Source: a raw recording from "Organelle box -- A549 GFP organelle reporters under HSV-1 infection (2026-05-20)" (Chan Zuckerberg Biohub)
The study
Live A549 human lung adenocarcinoma cells, each well carrying one of eight GFP-tagged organelle markers, are filmed uninfected or with mCherry-tagged herpes simplex virus 1 (HSV-1) at MOI 3, on a spinning-disk confocal.

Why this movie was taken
It is one of 16 fields of infected well C5 with the RAB11A marker; nine fields of uninfected well D5 are the control. The collection pairs organelle, label-free, virus and nuclear signals. Nobody chose this field for what it shows, so it may be uneventful. Top left: GFP-RAB11A (recycling endosomes), a maximum projection that may not span the cells' whole depth. Top right: label-free phase, one plane. Bottom left: the virus's mCherry, which fills infected cells, one plane. Bottom right: Hoechst (DNA), one plane. Eight frames, at 0, 3, 6, 9, 12, 15, 18 and 21 h after virus was added; 0.349 µm per pixel. Cells can move, divide or detach unseen between frames. Fluorescence is shown with gamma 0.7 and fixed contrast; the brightest parts can saturate. Bleaching, drift and focus are uncorrected. Fields of one well may overlap and are not independent replicates.

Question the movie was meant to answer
Do the RAB11A signal, cell shape, nuclei and viral mCherry change over 21 h after virus is added, and if so when and in which cells?

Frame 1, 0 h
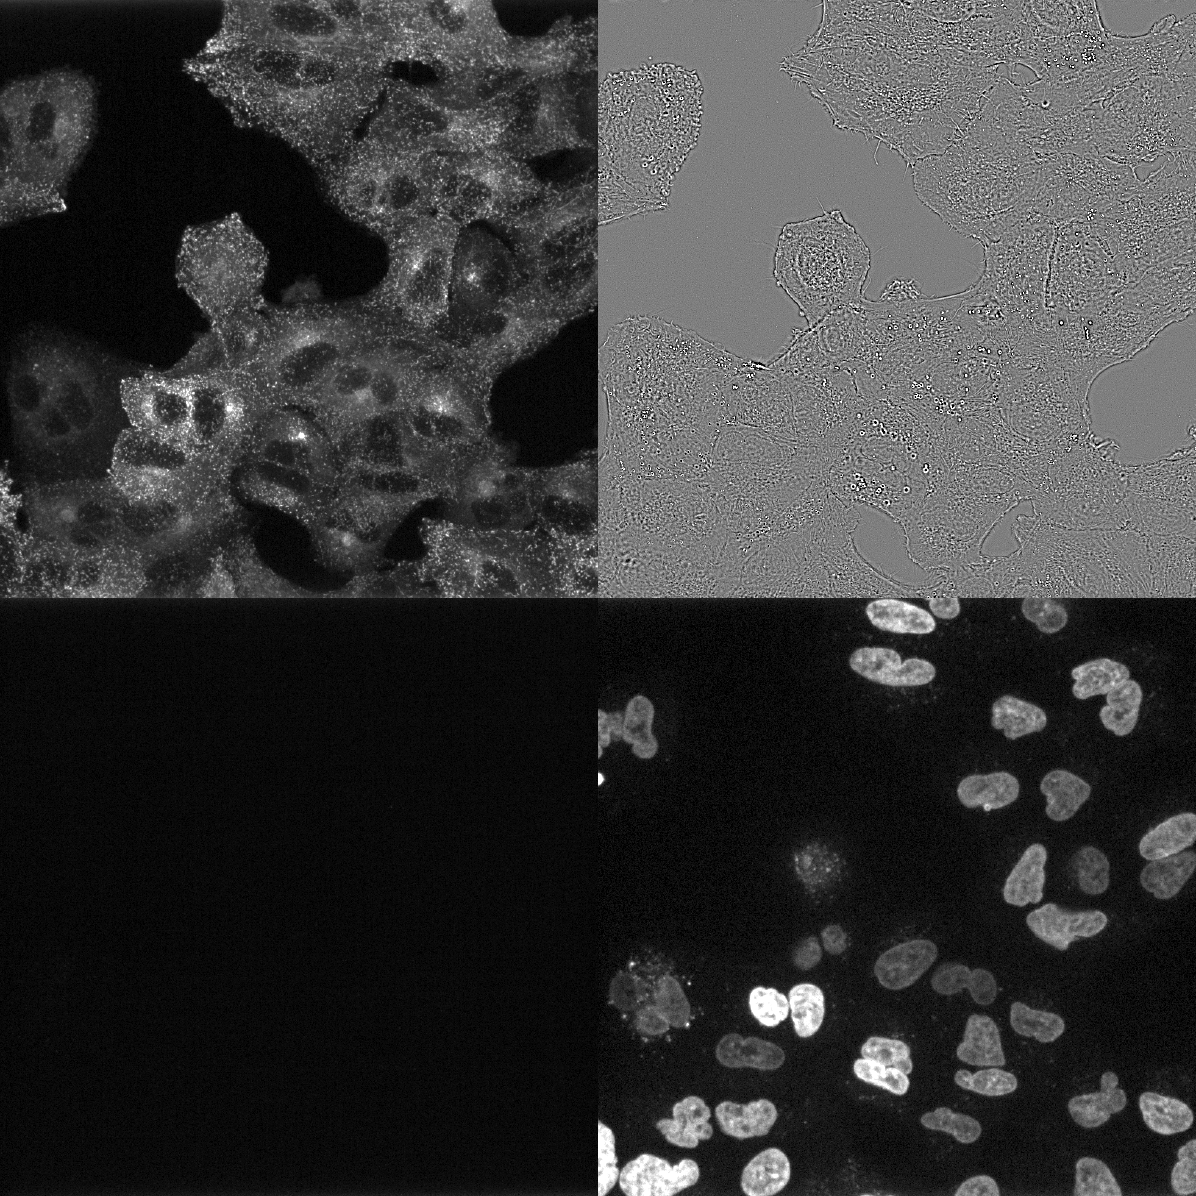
These A549 lung epithelial cells keep their surface supplied with receptors and adhesion proteins partly through RAB11A, a small GTPase on recycling endosomes. In other cells, motors carry these endosomes along microtubules and actin between a compartment near the centrosome and the plasma membrane. GFP-RAB11A fits that picture here: puncta fill the cytoplasm and reach free cell edges, while several cells also have a bright focus beside the nucleus, probably the pericentrosomal recycling compartment. Signal differs between neighbours, which may reflect marker expression or cell thickness.

The experiment asks what HSV-1 does to this system. From other work, capsids travel on microtubules to the nucleus, where viral DNA is replicated and packaged; new capsids then acquire envelopes from cytoplasmic membranes, in which RAB11 has been implicated.

For now the cells look uninfected. No cell shows viral mCherry, as expected before viral genes are expressed, although this cannot show whether virions have bound or entered. Cells are flat and spread in joined islands with open gaps, and the in-focus nuclei have interphase chromatin. Some nuclei are already lobed, and a dim cell at the island edge appears to hold several, so irregular nuclei alone will not indicate infection. A compact, thicker cell projects into one gap.

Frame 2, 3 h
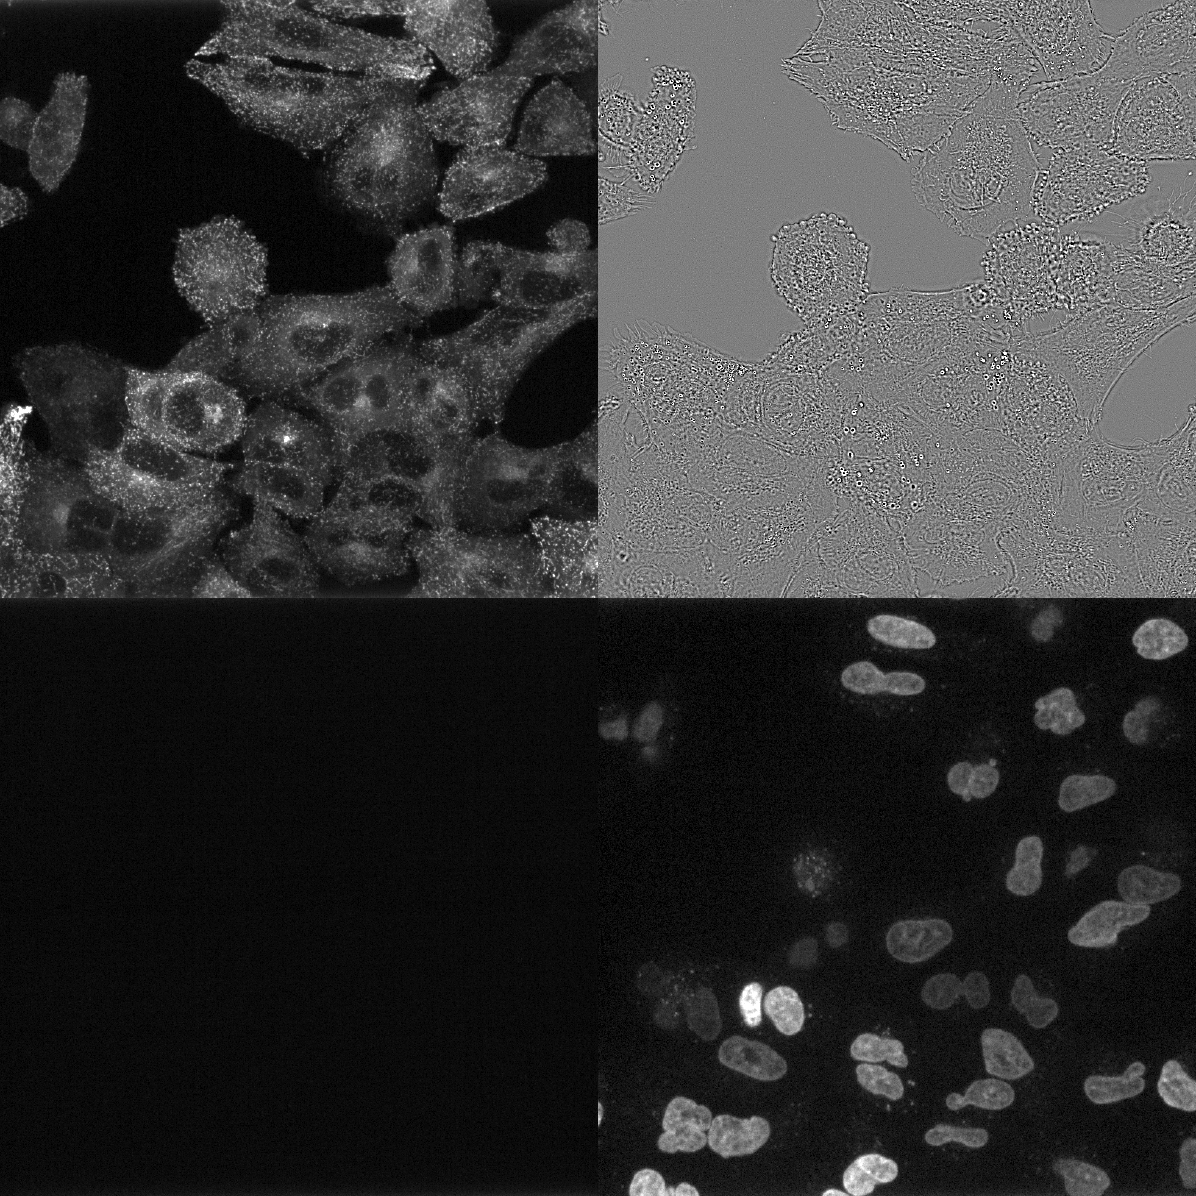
Cells of the upper-right island and the cell at the far left have begun to pull in their margins by 3 h, although none yet shows viral mCherry. Broad sheets have become more compact cells with beaded edges in phase and dark gaps between their RAB11A signals; some gaps may hold thin lamellae the projection misses. The loss is still local: cells cover about 71% of the field against 73% at 0 h, and the central sheet stays joined. Over the same interval three fields of the uninfected well instead spread, gaining 4 to 11 percentage points of cover, so ordinary motility or imaging stress is a poorer explanation than early infection. Adding virus, or a difference between the two wells, could still contribute. Such retraction would need actomyosin tension, weaker adhesion or both.

Recycling endosomes persist as scattered puncta, and some cells keep a juxtanuclear RAB11A focus, so the compartment has not generally collapsed. Many nuclei look dimmer, some with smoother chromatin and a clearer rim; uninfected nuclei dim too, by about a sixth, so bleaching accounts for part of this and it is not yet evidence of viral replication. Missing mCherry means only that reporter expression is undetectable, not that virus has failed to enter.

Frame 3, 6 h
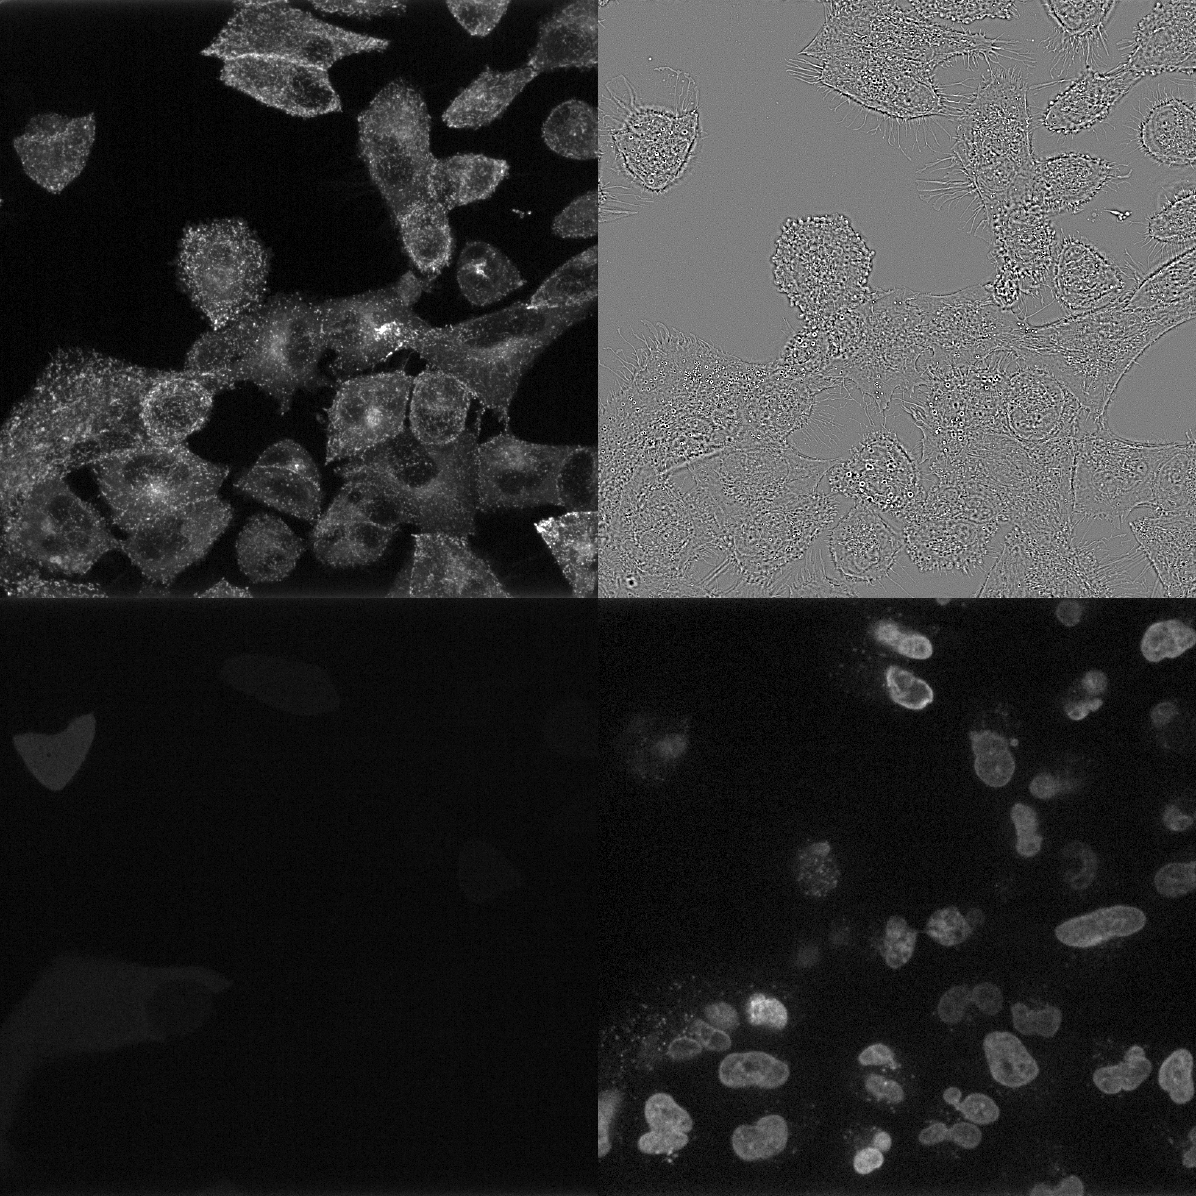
Viral gene expression has become detectable, but only in a few cells, and unevenly. mCherry is strongest in the isolated cell at far left, weaker in the large multinucleate cell at the left island edge, and barely visible in one upper cell and small cells at right. Differences in viral genome dose or start time probably explain this; onset spreads of more than 3 h are known even at higher dose (PMC5671993). In the faint upper and right-hand cells DNA forms a rim or crescent around a dim interior, which fits replication compartments pushing chromatin outward, though focus could mimic it.

Retraction has now opened the central sheet, leaving retraction fibres, and cell cover has fallen from about 71% to 56%. Most retracted cells lack detectable mCherry, yet uninfected fields kept filling in, so infection below the reporter's threshold is likelier than a general stress.

One central cell has apparently divided since 3 h: where one large nucleus lay, two smaller ones now sit apart, joined by a thin DNA strand, so chromosome separation was probably incomplete.

RAB11A shows no common response. The dim multinucleate cell has become about four times brighter and full of puncta, while one of two bright cells beside it has lost its outline, so fusion or overlap with that neighbour is possible. The small right-hand cell has a juxtanuclear focus, and one of the newly separated central cells has a bright cluster.

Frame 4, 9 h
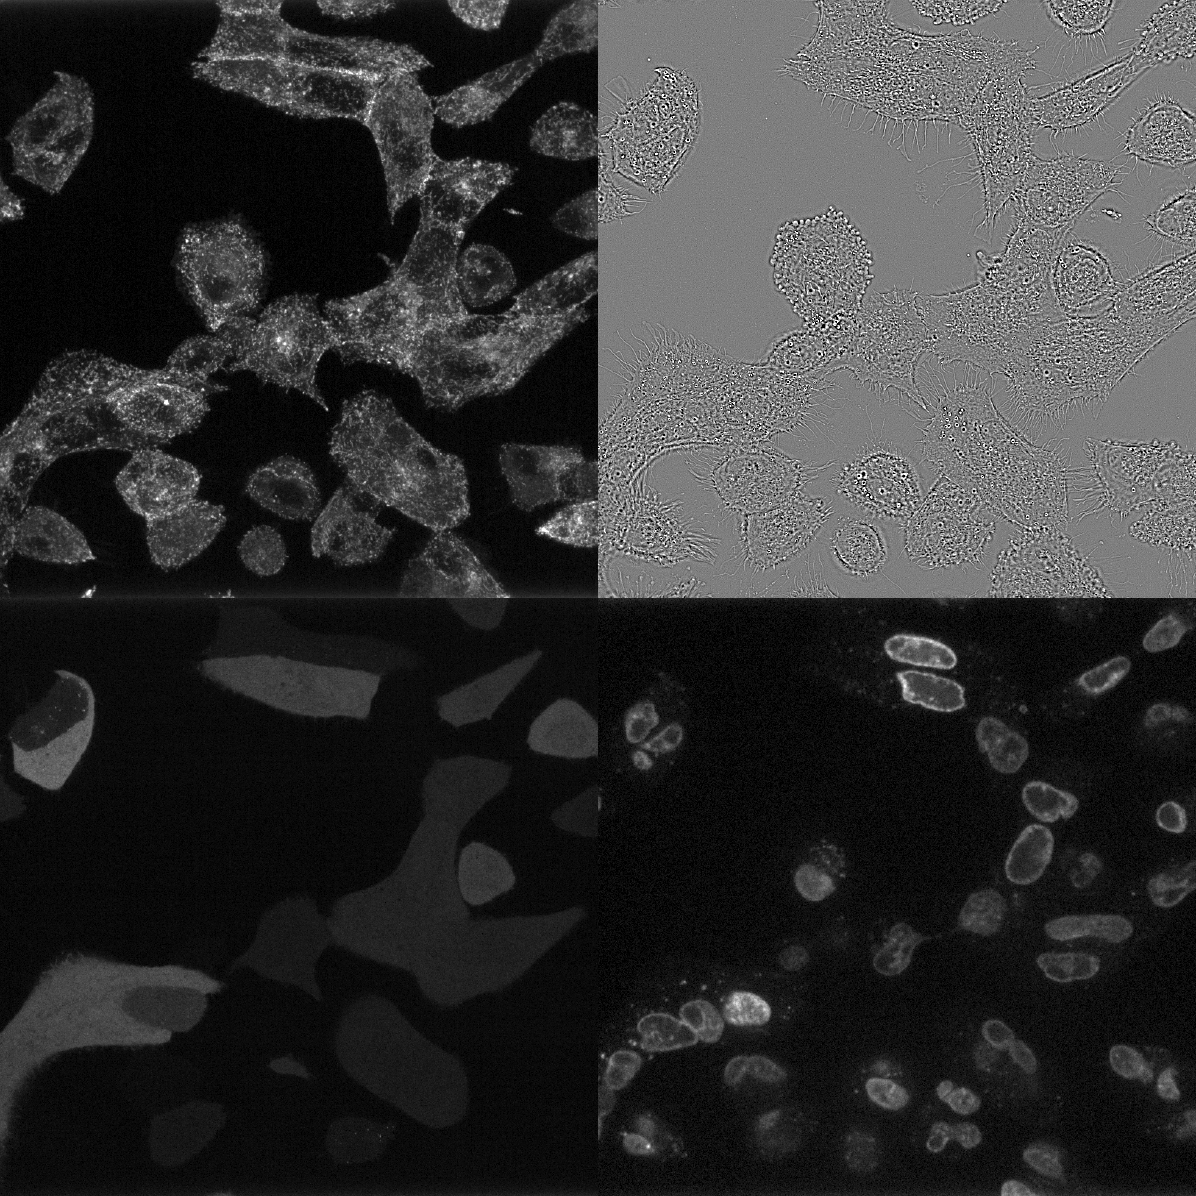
Viral gene expression has spread to much of the field between 6 and 9 h. mCherry has risen four- to sevenfold in cells already positive and now fills many others, yet touching cells differ sharply, as in the upper pair, so infections are still out of step. At far left, a dim cell now overlies the strongly positive one and already holds mCherry puncta, as does one small lower cell.

In the centre, one even mCherry level runs through a branched body containing several nuclei, where separate cell outlines stood at 6 h. Viral glycoprotein-driven fusion could mix their cytoplasm this way, though closely apposed cells with similar expression remain possible. The cell lying against the left multinucleate cell stays much dimmer, so it has not fused; this leaves open whether the other bright neighbour, whose outline vanished by 6 h, did.

Smoother, oval nuclei with DNA rims are now common, strengthening the case for replication compartments displacing chromatin. The small right-hand cell has lost its compact RAB11A focus, and the central bright cluster has gone; recycling endosomes there are scattered, perhaps through altered transport, but another positive central cell retains foci. Retraction continues, with cells covering about half the field. The upper pair has spread again, however, and shrunken mCherry-negative cells sit beside well-spread positive ones, so retraction does not track the reporter.

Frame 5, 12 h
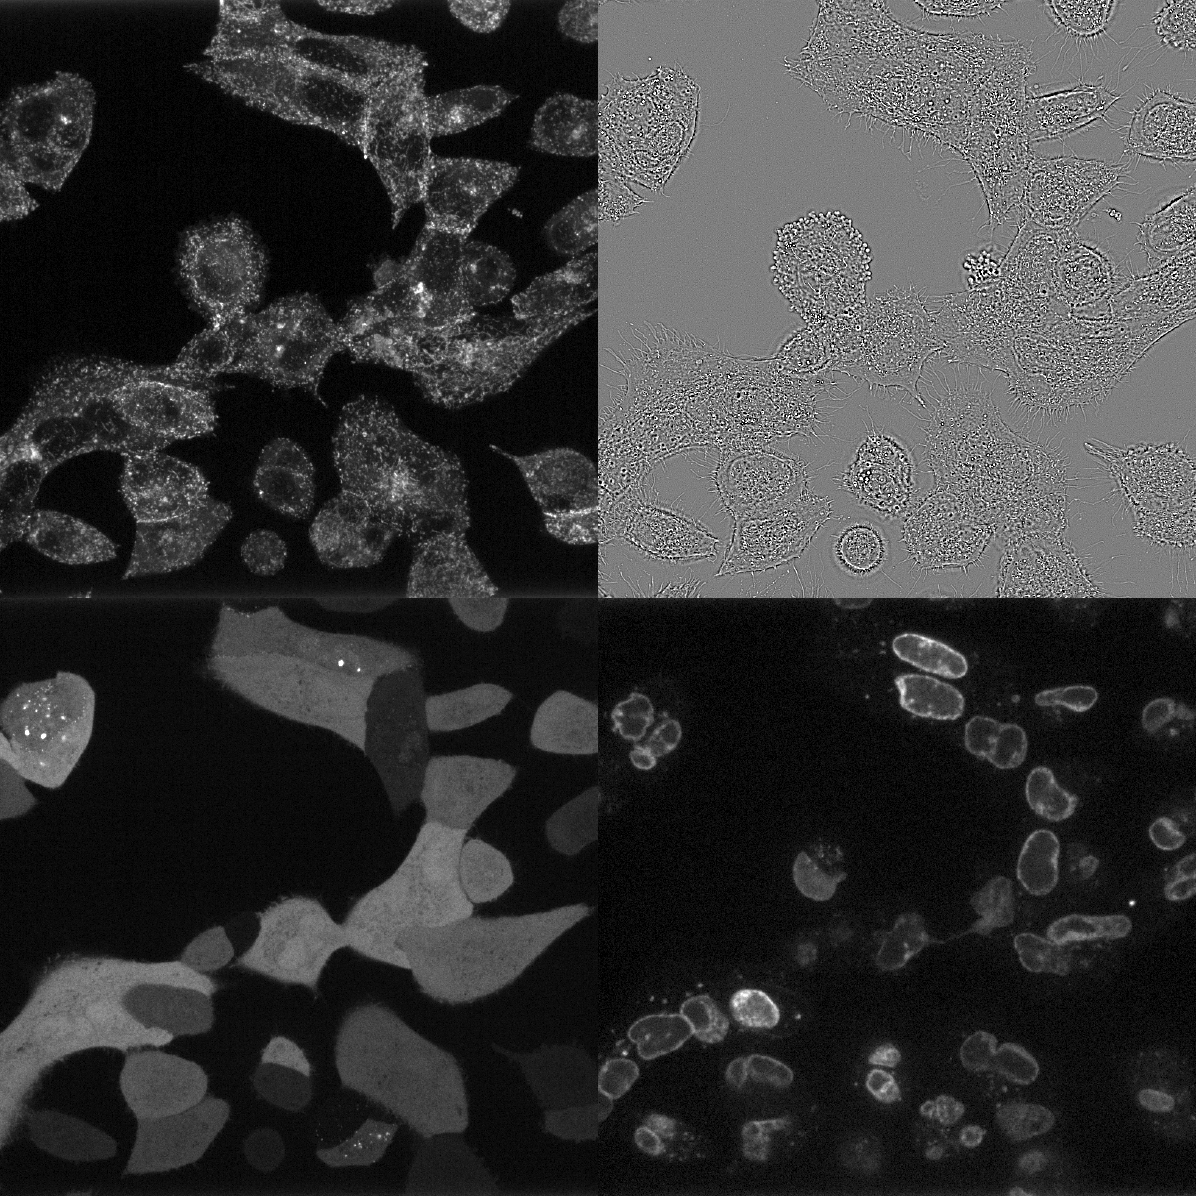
Viral gene expression has accelerated through the central sheet, where mCherry rose about four- to tenfold from 9 h, while lower-left cells that were faint or negative are now clearly positive. The thick, beaded cell in the gap remains negative, so infections are still out of step.

Sharp mCherry steps now divide the central branched body, so its even level at 9 h probably reflected adjoining cells expressing alike, not one large syncytium. Its middle part now matches the cell to its left across a narrow neck. The thin DNA strand seen since 6 h spans that neck, so these are probably the incompletely divided sisters, sharing cytoplasm or simply a similar infection; fusion is not needed to explain them.

mCherry puncta have multiplied in the dim cell overlying the far-left one and appear in a few others, perhaps lysosomal uptake or protein aggregates. Recycling endosomes have clustered near the nucleus in the middle cell, the far-left pair and the large lower cell, so the scattering at 9 h was not a lasting general response. In the right-hand central cell RAB11A instead spreads through a fine network of thin tubules. More nuclei show DNA rims around dim interiors, consistent with expanding replication compartments.

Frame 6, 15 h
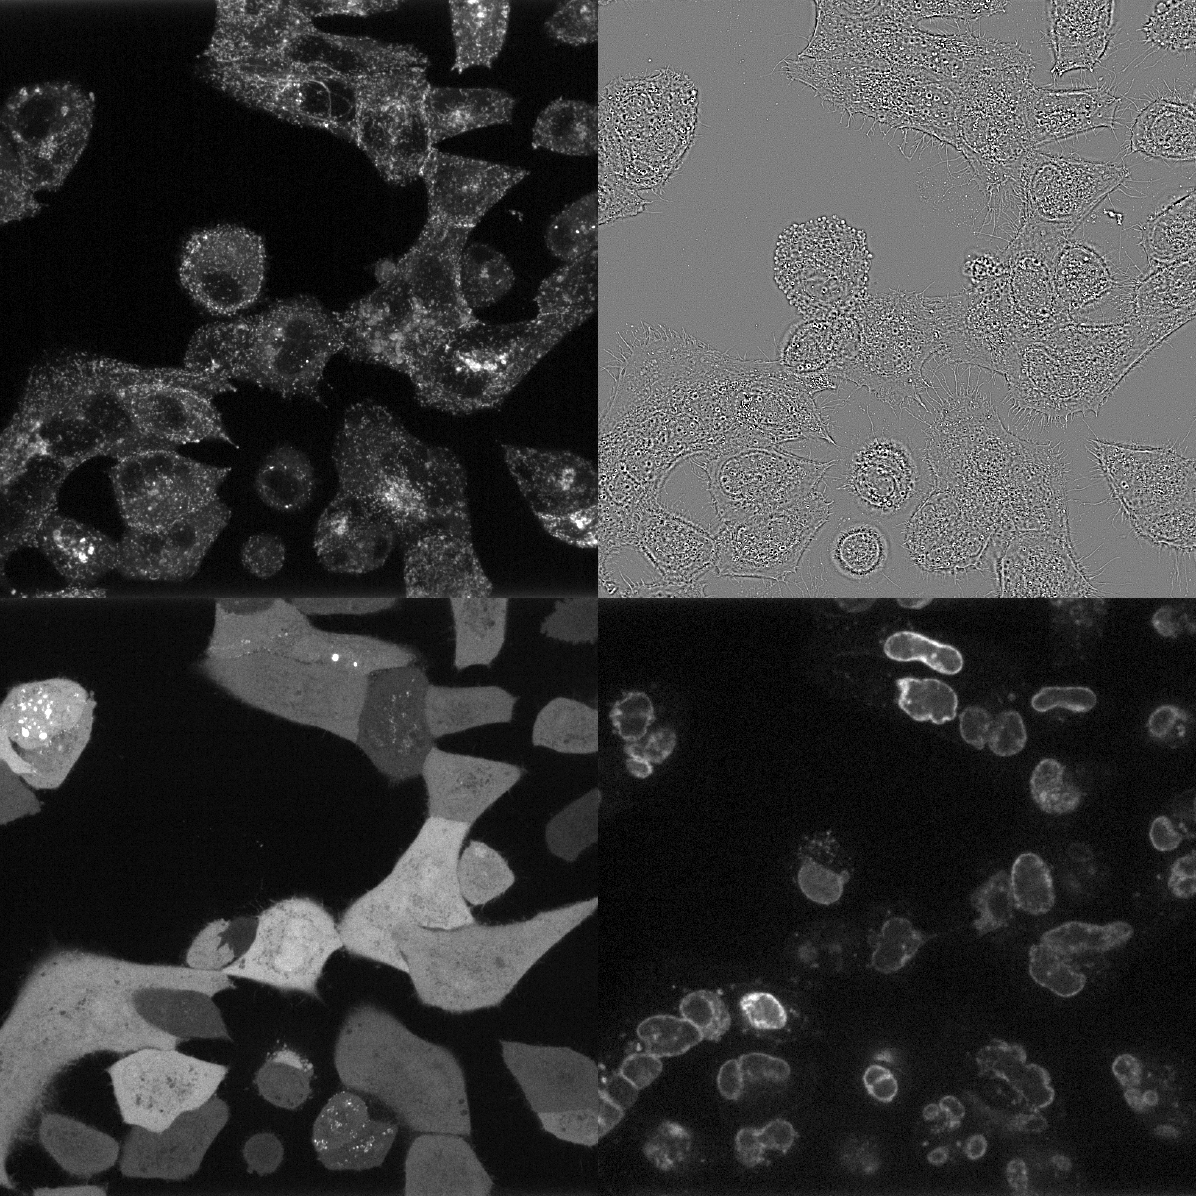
Viral gene expression keeps rising, but at cell-specific rates. mCherry climbs in the joined central cells and almost threefold in one lower-left cell while its attached neighbour changes little. In the upper pair the formerly dimmer cell overtakes its partner, which has plateaued. Neighbours keep sharp mCherry boundaries, even where a small positive and a dim cell interdigitate, arguing against widespread fusion. The beaded cell still lacks clear mCherry.

mCherry puncta have enlarged or multiplied in the upper of the two overlapping far-left cells and now stud the dim cell beside the upper pair. Uptake of neighbours' debris could explain puncta in so dim a cell, but aggregates remain possible. That cell has also withdrawn its long tail, yet most positive cells stay spread. Spots that exclude mCherry, probably vacuoles or lipid droplets, now mark the strong lower-left cell and some upper-right cells.

Recycling endosomes are gathering into larger clusters in more cells: the fine network in the right-hand central cell has given way to a bright cluster beside the nucleus, and a lower-left cell gains another, while the middle cell's foci fade. Some nuclei have become creased or scalloped, notably in the upper pair and the large lower cell, and chromatin looks granular in one upper-right nucleus that had a clean rim at 12 h, perhaps as replication compartments remodel chromatin and lamina.

